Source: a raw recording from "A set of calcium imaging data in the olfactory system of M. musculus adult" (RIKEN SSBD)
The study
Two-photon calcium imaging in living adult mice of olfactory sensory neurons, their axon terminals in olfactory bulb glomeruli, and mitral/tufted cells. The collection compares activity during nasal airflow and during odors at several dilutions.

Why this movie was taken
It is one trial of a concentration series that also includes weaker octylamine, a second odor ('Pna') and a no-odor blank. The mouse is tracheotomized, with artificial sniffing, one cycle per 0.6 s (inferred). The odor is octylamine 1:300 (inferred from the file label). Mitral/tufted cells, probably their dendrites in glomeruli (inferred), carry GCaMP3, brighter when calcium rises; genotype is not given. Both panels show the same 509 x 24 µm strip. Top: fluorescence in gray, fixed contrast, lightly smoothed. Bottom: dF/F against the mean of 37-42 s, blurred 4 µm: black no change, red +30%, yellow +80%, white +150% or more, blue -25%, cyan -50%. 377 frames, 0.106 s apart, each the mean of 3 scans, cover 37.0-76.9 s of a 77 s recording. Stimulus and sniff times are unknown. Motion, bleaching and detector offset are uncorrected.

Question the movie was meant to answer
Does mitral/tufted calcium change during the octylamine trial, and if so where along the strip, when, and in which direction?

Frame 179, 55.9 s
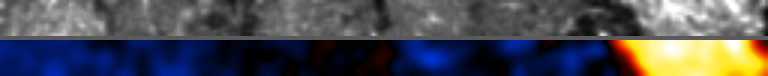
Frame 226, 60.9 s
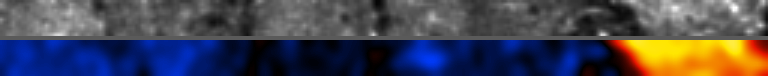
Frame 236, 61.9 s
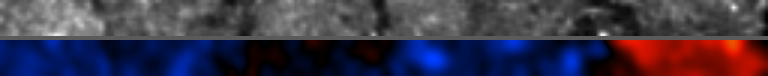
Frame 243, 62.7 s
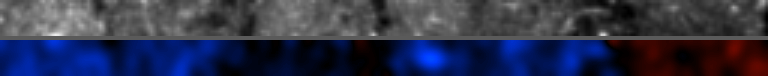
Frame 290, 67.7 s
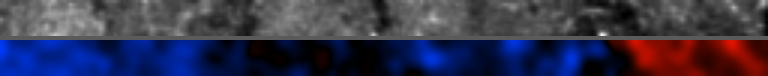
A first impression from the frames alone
Octylamine brings the third region to about its no-sniff level, and loss of the rhythm adds no further fall. From the notes' measurements, the third region sits 7-12% low without pulses during and after the odor, then 6-11% low once the rhythm stops at 70 s. The first territory keeps about half its pulses during odor at 14% low and drops to 25% when the rhythm stops. Inference: concentrated octylamine may remove the sniff-driven component (occlusion) and need not add inhibition below rest. This would fit block of airflow responses in sensory neurons or presynaptic inhibition of their terminals. The brief partial recovery just before 70 s limits how strictly occlusion can be claimed, and drift could shift either level.

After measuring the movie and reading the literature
Strong odors drop a glomerulus to no-airflow level
In one patch of one mouse's smell center, two concentrated odors (one trial each) wiped out the sniff-by-sniff signal and lowered brightness to about the level reached later when sniffing stopped, but the cause is untested and the sensor might miss any further inhibition.

What could not be tested comes first: flow was not stopped during the odor peak, sensory terminals are not imaged, and GCaMP3 may not report inhibition of silent cells. The cause is therefore open.

Each artificial sniff brightens mitral/tufted dendrites here even without odor, and this stops near 70 s in all 5 of 5 movies, giving each trial a no-flow reference (inferred from the signal; no traces).

The observation stands. In octylamine 1:300 the third region falls from +0.4% with 14.5% pulses to -20.0% with 0.7%, and sits at -18.4% once the rhythm ends; the odor drop is 1.09 of the no-flow drop. The first territory keeps 9.4% pulses at -21% and then falls to -39%. The ratio is stable over 36 window choices (1.06-1.11) and 11 of 13 small bins, has the same spatial map (r 0.98), and is the same in the lower panel.

It repeats in 1 of 4 other movies, and that one is the better case: with Pna 1:100 the region falls to -16.2%, recovers to about -4%, and falls to -16.5% at the stop (ratio 0.98). The blank (0.37), octylamine 1:2700 (0.38) and 1:8100 (-0.50) do not show it. So it is 2 of 2 strong-odor trials and 0 of 3 others, in one region of one mouse.

Several results count against a strict reading. Against the last two cycles before the stop there is a further fall of 2.9% in octylamine, because the region had begun to recover. The blank itself dips by about 10%. The octylamine no-flow period may hold residual odor, since the right-hand region climbs to +130%. A rough landmark correction gives 1.63 and 0.73; the landmark is poor, but the match should be read as approximate.

Equality fits removal of sniff-driven input. It would also follow if the cells were silent in both states: shared signal between the region's halves vanishes in both. So 'need not add inhibition' is allowed, not shown. The right-hand neighbor is as active at 1:8100 without suppressing this region, so it alone is not the cause; sensory block, presynaptic and postsynaptic inhibition remain.

The nearest opened paper, PMC6597857, reports odor suppression of sniff-linked M/T activity that is visible only with enough ongoing activity. Flow dependence of bulb activity is known (PMC3027679; PMC13116878), as is suppression that depends on concentration (PMC11908152). What is left is the within-trial match of the two levels. The probable source paper could not be read and may already plot it.

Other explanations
1. Firing or indicator floor: cells silent in both states and GCaMP3 blind to further inhibition. Covariance between two halves of the region falls from 30 to -0.35 (odor) and 0.56 (no flow) in octylamine, from 16 to 0.35 and 0.14 in Pna. About 50%; can coexist with occlusion. It removes the ground for 'adds no inhibition below rest'.
2. Lateral or postsynaptic inhibition with sensory input intact: about 35%. The right region reaches +225% at 1:8100 and +235% at 1:2700 without silencing the third region, so that neighbor alone does not set it; unseen glomeruli could.
3. Block of sensory-neuron airflow responses, or presynaptic inhibition: about 45% together; untested. Rise at 1:8100 and loss at 1:300 would also allow depolarization block or adaptation: about 20%.
4. Slow axial drift or bleaching making the equality partly accidental: about 15%. It cannot explain pulse loss or the Pna recovery, but could shift levels by several percent. Pre-odor linear detrending leaves 1.07 and 1.04.
5. Valve or carry-over: the blank dips to -10.1% with pulses 11.0 of 14.3, so part of the mean drop may not be odor; it does not abolish pulses.
(Probabilities are not exclusive.)

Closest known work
Nearest opened: PMC6597857 (passages), artificial inhalation and M/T imaging; odor suppression of ongoing activity, visible only when ongoing activity is high enough. Same: sniff-driven preparation, floor problem. Differs: cell bodies, 0.25 Hz, and no flow-stop comparison in the passages read. Left as new: the within-trial match of odor and no-flow levels in 2 of 2 strong-odor trials of one region.
PMC3027679 (passages): rat; stopping nasal flow abolishes respiration-related slow oscillation. Differs: electrodes, no odor-versus-no-flow level in the passages read.
PMC13116878 (passages): nostril plug lowers basal glomerular calcium. Differs: awake, no odor occlusion test in the passages read.
PMC11908152 (passages): M/T glomeruli with suppression or reduced response as concentration rises. Differs: no airflow floor.
PMC7335155 (passages): odor antagonism in sensory neurons; inhibitory responses seen in glomeruli. Differs: not airflow.
PMC5179112, PMC7378796 (not opened; abstract openings): respiration-driven excitation and inhibition.

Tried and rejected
Processing of the raw data: averaging 3 scans (0.106 s) still samples the 0.6 s pulses about 6 times; both panels share the raw data, so agreement tests gamma and offset only, not drift; the excerpt starts at 37 s, so earlier flow history is unseen; blur (4 um) and contrast do not create a ratio of 1 in only 2 of 5 trials.
Landmark correction was run and goes against exact equality (1.63, 0.73), but it is unreliable because the landmark changes by -0.4, -20.4, -19.9, -14.8 and +28.8% across trials. Another bright spot, x 368-378, rises during Pna together with the neighboring second region (83 to 128), so it is not inert.
Automatic 1/e fit at odor onset was unusable in the blank and weak-odor trials; in octylamine 1:300 it gave 0.74 s, slower than 0.53 s.
Comparison with other trials' floors: the blank's no-flow level is -24.5%, lower than octylamine's -18.4%; baselines differ, so the within-trial ratio was used.

